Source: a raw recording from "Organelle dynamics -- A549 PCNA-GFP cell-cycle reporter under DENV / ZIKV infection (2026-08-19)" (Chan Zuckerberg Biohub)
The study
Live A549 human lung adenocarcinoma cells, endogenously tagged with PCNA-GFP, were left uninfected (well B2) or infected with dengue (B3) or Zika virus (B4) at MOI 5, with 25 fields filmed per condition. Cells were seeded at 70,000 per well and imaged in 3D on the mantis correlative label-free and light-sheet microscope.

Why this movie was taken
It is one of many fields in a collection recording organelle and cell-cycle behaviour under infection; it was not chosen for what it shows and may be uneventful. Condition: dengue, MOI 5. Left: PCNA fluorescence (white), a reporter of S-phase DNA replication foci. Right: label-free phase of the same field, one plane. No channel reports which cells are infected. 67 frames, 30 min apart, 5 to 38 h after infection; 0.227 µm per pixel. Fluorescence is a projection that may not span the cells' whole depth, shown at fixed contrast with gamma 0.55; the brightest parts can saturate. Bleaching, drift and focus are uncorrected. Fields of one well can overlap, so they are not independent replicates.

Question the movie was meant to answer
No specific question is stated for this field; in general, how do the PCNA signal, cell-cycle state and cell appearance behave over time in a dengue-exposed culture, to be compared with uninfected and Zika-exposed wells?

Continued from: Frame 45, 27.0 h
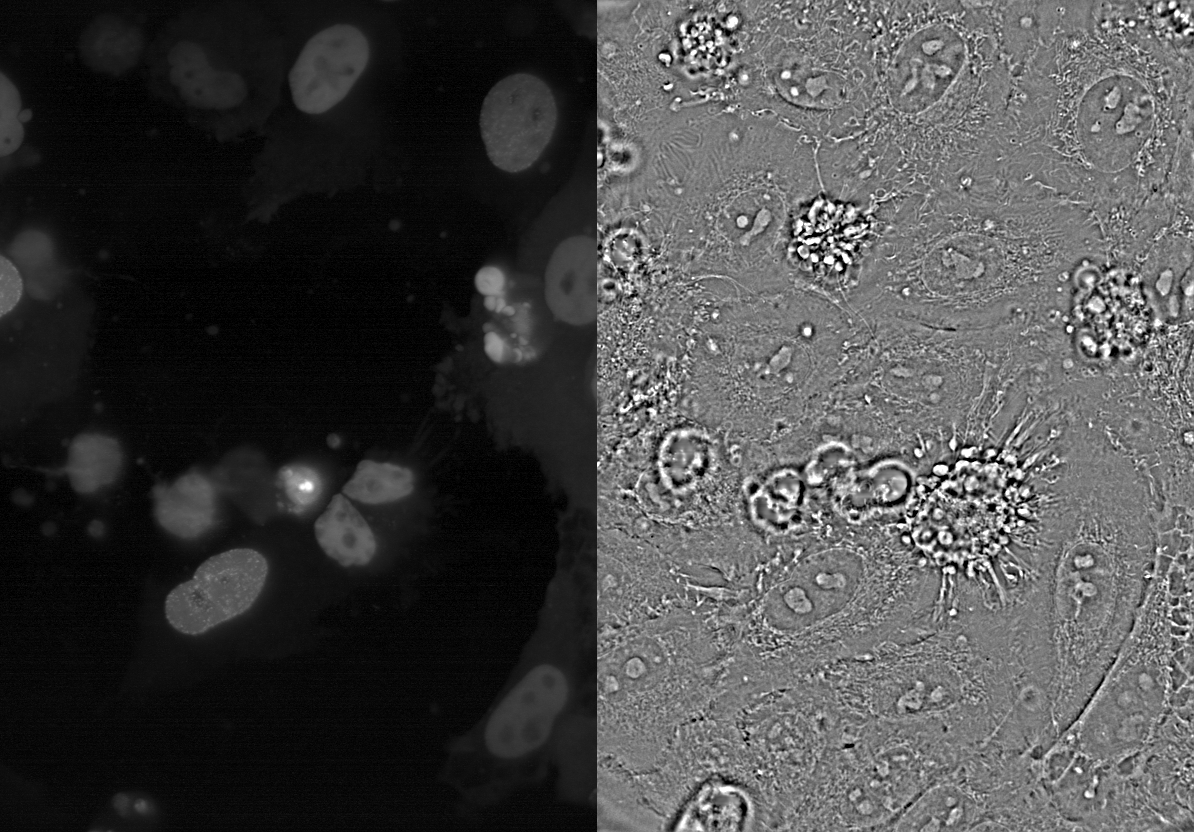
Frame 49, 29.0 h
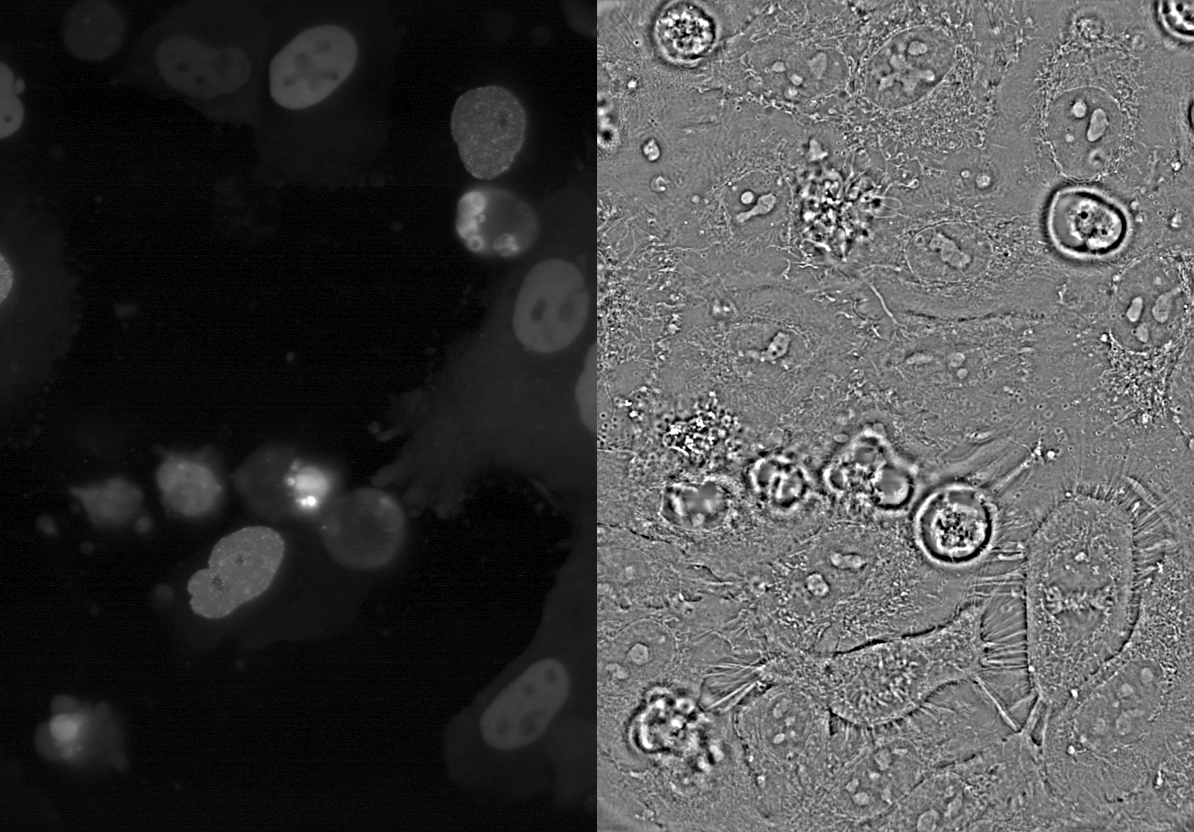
The binucleate cell completes the nuclear stage of apoptosis. Its two angular nuclei break into PCNA-containing lobes by 27.5 h, the lobes shrink by 28.0 h, and by 29.0 h the cell is a smooth sphere with dim, diffuse PCNA and no nuclei. The large-nucleus cell, about an hour ahead, forms PCNA shells around dark cores, perhaps condensed chromatin, and is also smooth by 28.5 h. Blebbing has therefore stopped in both, probably as actomyosin contraction fails or the cells swell; retained PCNA argues against full lysis.

Beside them, two PCNA-negative cells enter mitosis in the same half hour. Both have intact nuclei with nucleoli at 28.5 h; at 29.0 h both have drawn in onto retraction fibres, their nuclear outlines are gone, one holds a sharp transverse metaphase plate and the other a granular band. Like earlier dividers in this population, they barely round.

The upper-right nucleus becomes speckled again from 28.0 h, consistent with renewed PCNA loading or chromatin condensation. The indented nucleus, its sister, keeps its sparse dots for two hours, so it has not cleanly finished S; stalled forks or repair sites are possible. Neither sister has made late-S clusters or divided.

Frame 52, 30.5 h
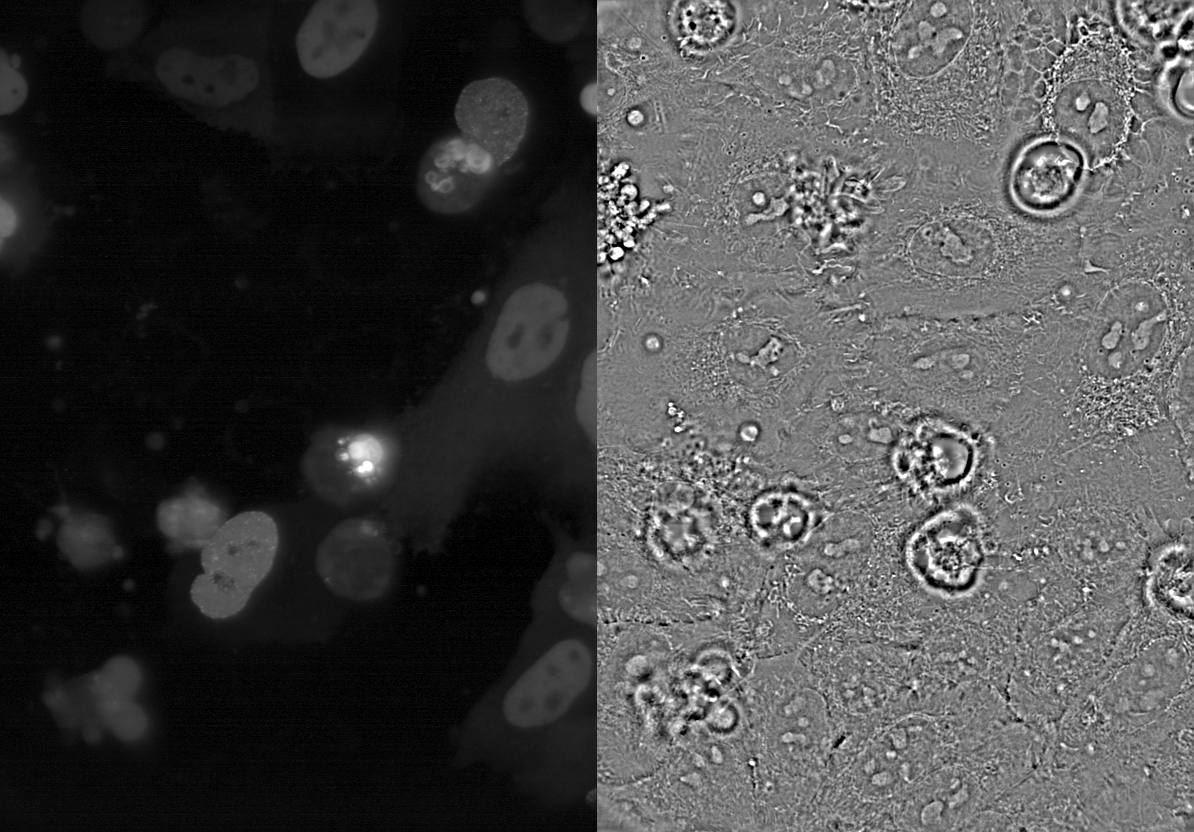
Two PCNA-negative lower cells complete division while death continues at the margins. One is pinched by a cleavage furrow at 29.5 h, with a dense bar on each side that is probably separated chromatin, and by 30.0 h its daughters have flattened. The neighbour that held the metaphase plate has already flattened at 29.5 h, with no nucleus visible, and by 30.0 h two separate clusters of new nucleoli stand in its place, so it divided slightly ahead and its furrow fell between frames.

The left-edge cell, which kept sparse PCNA dots for hours, is spread at 30.0 h but a granular, blebbing cluster with concentrated PCNA at 30.5 h, so apoptosis is likely. The large-nucleus corpse now lies against the upper-right cell, its PCNA shells still sharp, so its contents remain compartmentalised. That neighbour keeps an intact, finely speckled nucleus with nucleoli, making chromatin condensation for mitosis less likely, but its margin draws in and becomes beaded with vacuoles, perhaps early stress. The indented nucleus still holds sparse dots after 3.5 h, favouring persistent stalled or repair sites over a normal S-phase exit.

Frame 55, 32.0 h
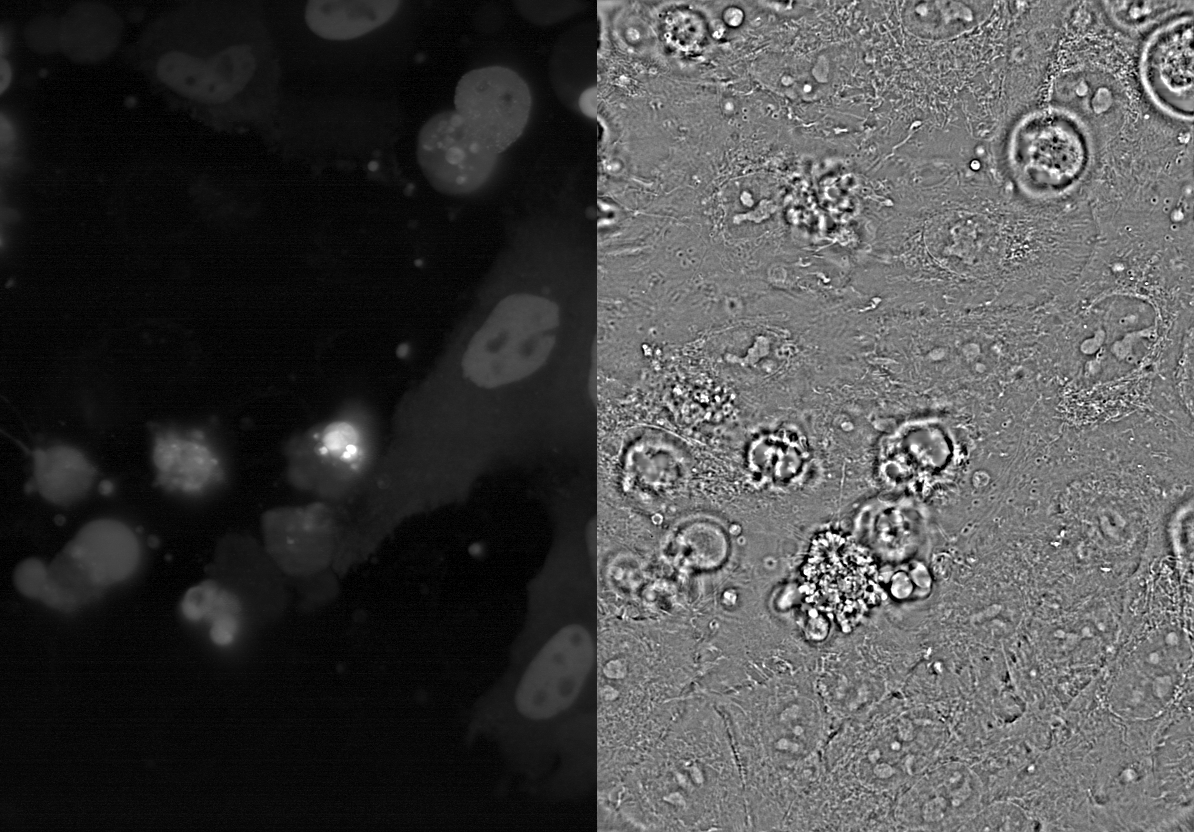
The indented-nucleus cell now dies, about 18 h after entering S and without having divided. Its nucleus is intact with sparse PCNA dots at 31.0 h. By 31.5 h the cell has retracted onto a fan of fibres and its nucleus is small, angular and mottled. By 32.0 h PCNA sits in separate lobes inside a granular, blebbing body. PCNA never fills the cell as it did in mitosis, so apoptosis is strongly favoured. The earlier persistent dots fit replication stress, but cannot show that it caused death or that dengue was involved.

The binucleate cell's corpse lies against the contracting cell at 32.0 h, perhaps pulled in by it. The large-nucleus corpse keeps its PCNA shells until 31.5 h, then holds mostly diffuse PCNA with small dots, so its internal compartments are probably breaking down.

Its upper-right neighbour loses its beaded margin and most of its nuclear speckle by 32.0 h while keeping nucleoli, so the stress I suggested was apparently reversible.

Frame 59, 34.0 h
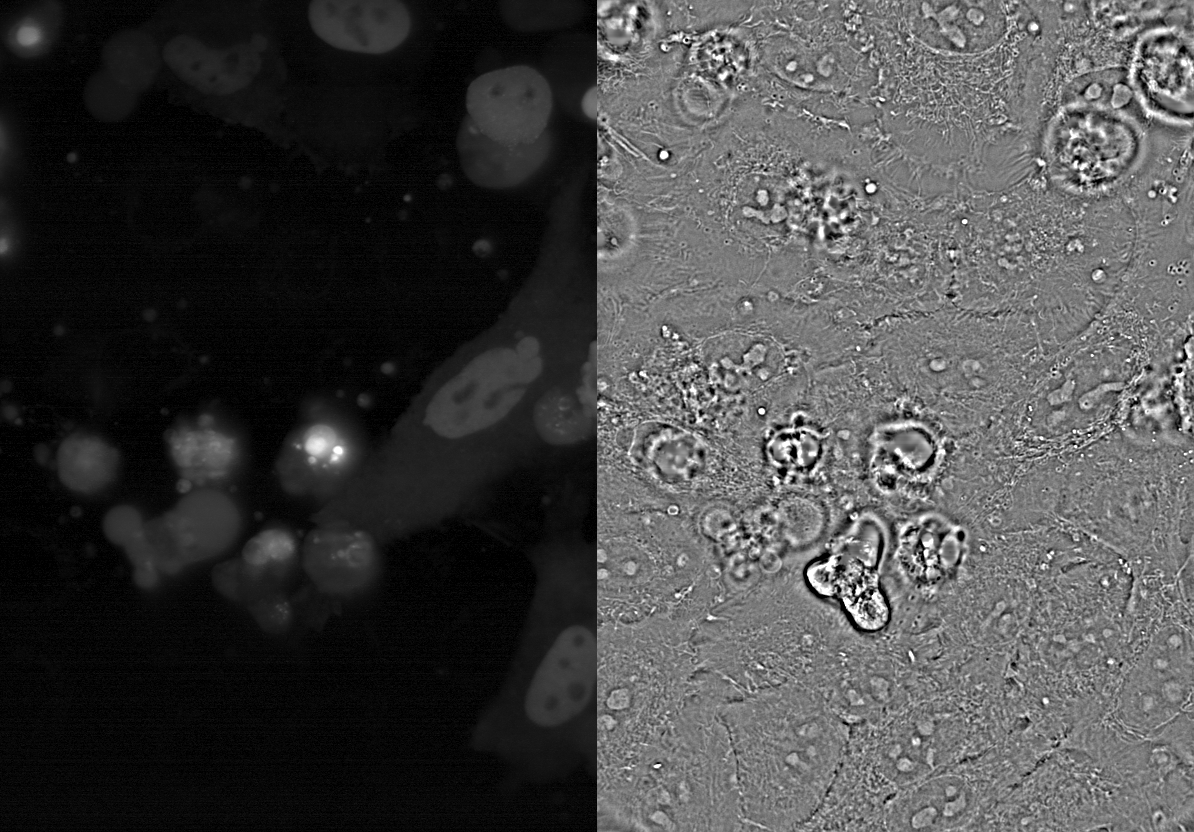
The indented-nucleus cell moves from blebbing to compaction. It is still densely granular at 32.5 h, draws into an angular body tethered to the binucleate cell's corpse at 33.5 h, and by 34.0 h is a smooth-lobed, refractile form. Its PCNA lobes separate at 33.5 h and adjoin again by 34.0 h, as contraction rearranges retained nuclear remnants, further supporting apoptosis. The large-nucleus corpse loses its remaining dots, consistent with its contents mixing.

A PCNA-negative cell above them divides. Its nucleus is granular at 32.5 h, it draws in onto retraction fibres at 33.0 h with a transverse plate, and a narrow cleft separates two flattening halves at 33.5 h. By 34.0 h a group of new nucleoli stands on either side of the remaining midline. As in the earlier PCNA-negative divisions, the cell barely rounds and is spread again within an hour.

The large right-hand cell's nucleus elongates and keeps a small PCNA-containing bud from 33.0 h, perhaps a nuclear-envelope bleb or an adjoining micronucleus. At the right edge, a granular cell with mottled PCNA appears at 34.0 h, its fate unclear.

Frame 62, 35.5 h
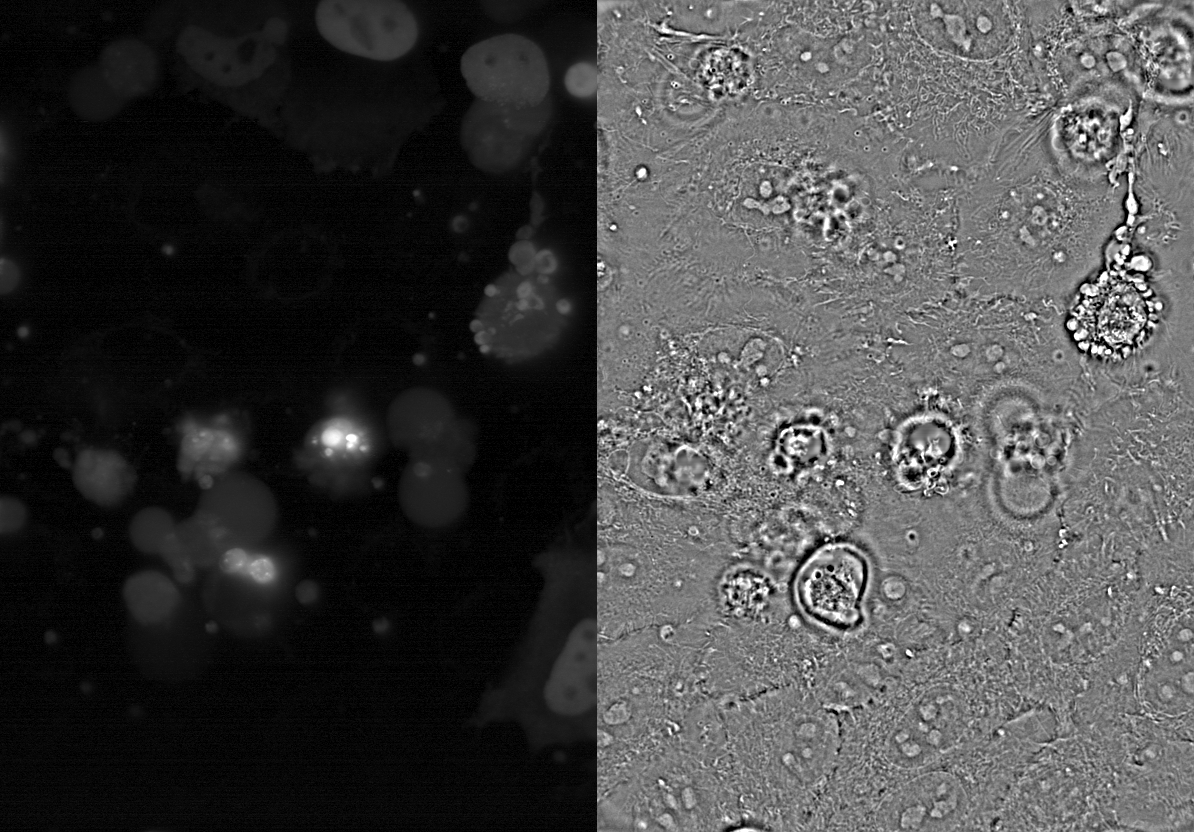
The large right-hand cell now dies, probably by apoptosis, about 2 h after its nucleus first budded. At 34.5 h it is still spread, but its nucleus is more lobed and its upper margin has narrowed to a stalk. By 35.0 h it has retracted into a granular body on that stalk, with PCNA in a shrunken, textured mass rather than filling the cell as in mitosis. By 35.5 h it is smaller and heavily blebbed, and PCNA forms small bodies and shells. The nuclear lobing may have been an early sign of damage.

The corpse under its margin was probably dragged along, then left behind; it balloons into smooth lobes with diffuse PCNA, consistent with late swelling without full lysis. The indented-nucleus corpse merges into one rounded body, keeping two compact PCNA-rich nuclear remnants.

The right-edge granular cell is gone by 34.5 h, and another granular body appears among the corpses by 35.5 h, so some are probably detached and drifting. Many PCNA-negative cells stay spread.

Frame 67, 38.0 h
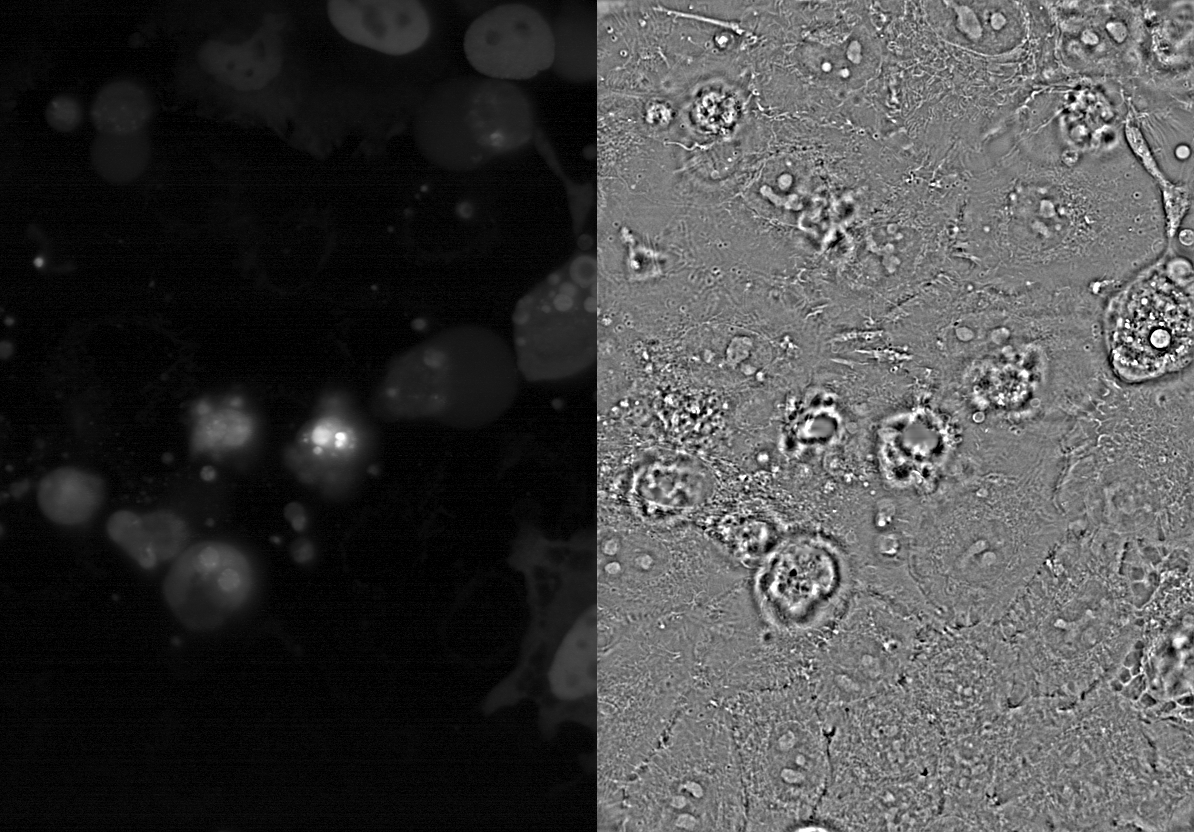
The large right-hand cell leaves its blebbing phase within half an hour: by 36.0 h it is angular and pulled out on thin processes, one reaching the balloon-like corpse. It then becomes smoother and vacuolated, with PCNA in shells and small bodies on a diffuse background. No PCNA-enriched nucleus re-forms, so late apoptosis still fits better than recovery. The indented-nucleus corpse keeps two bright PCNA-rich remnants until 37.5 h. By 38.0 h they are dim while the rest of the body is brighter, so PCNA has probably leaked from failing compartments into a body whose outer membrane still holds.

PCNA-negative cells divide even now. Two neighbours at the lower edge draw in together at 37.0 h; the upper one is furrowed with a dense bar in each half at 37.5 h and flattens by 38.0 h, while the lower, with a band across it, is cut by the border.

The surviving PCNA-positive nuclei are diffuse and have not cycled. The upper-edge nucleus that finished S by 14.5 h has gone almost 24 h without dividing, and the lower right-edge nucleus, born in the 7.0–7.5 h mitosis, has shown no S phase in about 30 h; its cytoplasm now turns lacy, perhaps early stress. Its diffuse PCNA is no dimmer than at 14.5 h, so bleaching is not hiding foci. In two of three uninfected fields filmed alike, replication foci are plain at this hour and few cells have died, so the arrest and death here probably follow virus exposure, though no marker shows which cells are infected.

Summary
PCNA spreads through the nucleoplasm outside S phase, gathers at replication sites during S phase and fills the cell when the nuclear envelope breaks down in mitosis. Four PCNA-positive mitoses were completed by 7.5, 8.5, 11.0 and 18.0 h. For the three whose S exit was seen, G2 lasted about 2–4 h. Both daughters of the 8.0 h mitosis entered S at 13.5–14 h. No PCNA-positive mitosis is seen in this field after 18.0 h. Nuclei that finished S instead waited: one for about 9 h and one for 8 h before dying, and one for almost 24 h to the end.

Death began at 16.0 h. Two sisters collapsed together at 17.0 h, and further deaths followed at about 22–23, 25.5–27, 30.5, 31.5 and 35 h. The usual order was retraction, blebbing, and PCNA concentrating in shrunken nuclear remnants, then smooth or ballooned bodies that kept PCNA. This favours apoptosis with late loss of internal compartments over early lysis. PCNA-negative cells mostly survived and went on dividing: at least seven divided between 16.5 and 38.0 h, drawing in onto retraction fibres with a dense plate and respreading as two cells within an hour.

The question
Largely answered at the level of fields, not of single cells. At 5.0 and 13.5 h, S-phase patterns are asynchronous in spread cells; by 29.0 h most tracked PCNA-positive cells are dead or lack a clear S pattern, and at 38.0 h the few intact ones are diffuse. Bleaching does not explain this: a persistent diffuse nucleus is as bright at 36.5 h as at 14.5 h. Granular or rounded bodies cover about 5–11% of this field from 17 h on and reach 19% in a second dengue field and 16% in a Zika field, but stay below 3% in three uninfected fields, two of which still show plentiful S-phase foci late on. Illumination alone is therefore an unlikely cause and virus exposure a probable one, with one well per condition. In other A549 work, dengue at MOI 5 left about 16% dead cells at 48 h (PMC3817122). Which cells here are infected remains unknown.

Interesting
PCNA-positive cells supplied about eleven probable deaths and no divisions after 18.0 h; PCNA-negative cells supplied one clear death and at least seven divisions. The tagged cells may be more susceptible to infection or its consequences, or tag and light may add to viral stress. Confidence is high for the pattern in this field, low for the cause. Test: score both classes in all wells with dengue NS3 or dsRNA staining, and compare infection rates and interferon response.

The two sisters born at 8.5 h entered S together, but one lost its dense foci at about 23.5 h and the other at 27.0 h. Neither formed late clusters, both kept sparse dots for hours, and neither divided. A long S phase alone is not abnormal here, since the right-edge nucleus spent at least 12.5 h in S and did form late clusters; the missing late pattern and missing mitosis are the oddity. Replication stress with G2 arrest is plausible but unproven. Test: EdU pulses with γH2AX, RPA and cyclin B1 staining, infected against uninfected.

The touching nuclei died inside one body at 27.0 h after 22 h without S phase, suggesting a binucleate, arrested cell. Confidence is moderate without a membrane marker. Test: membrane labelling with p53 and p21 staining, and binucleate frequency in each well.

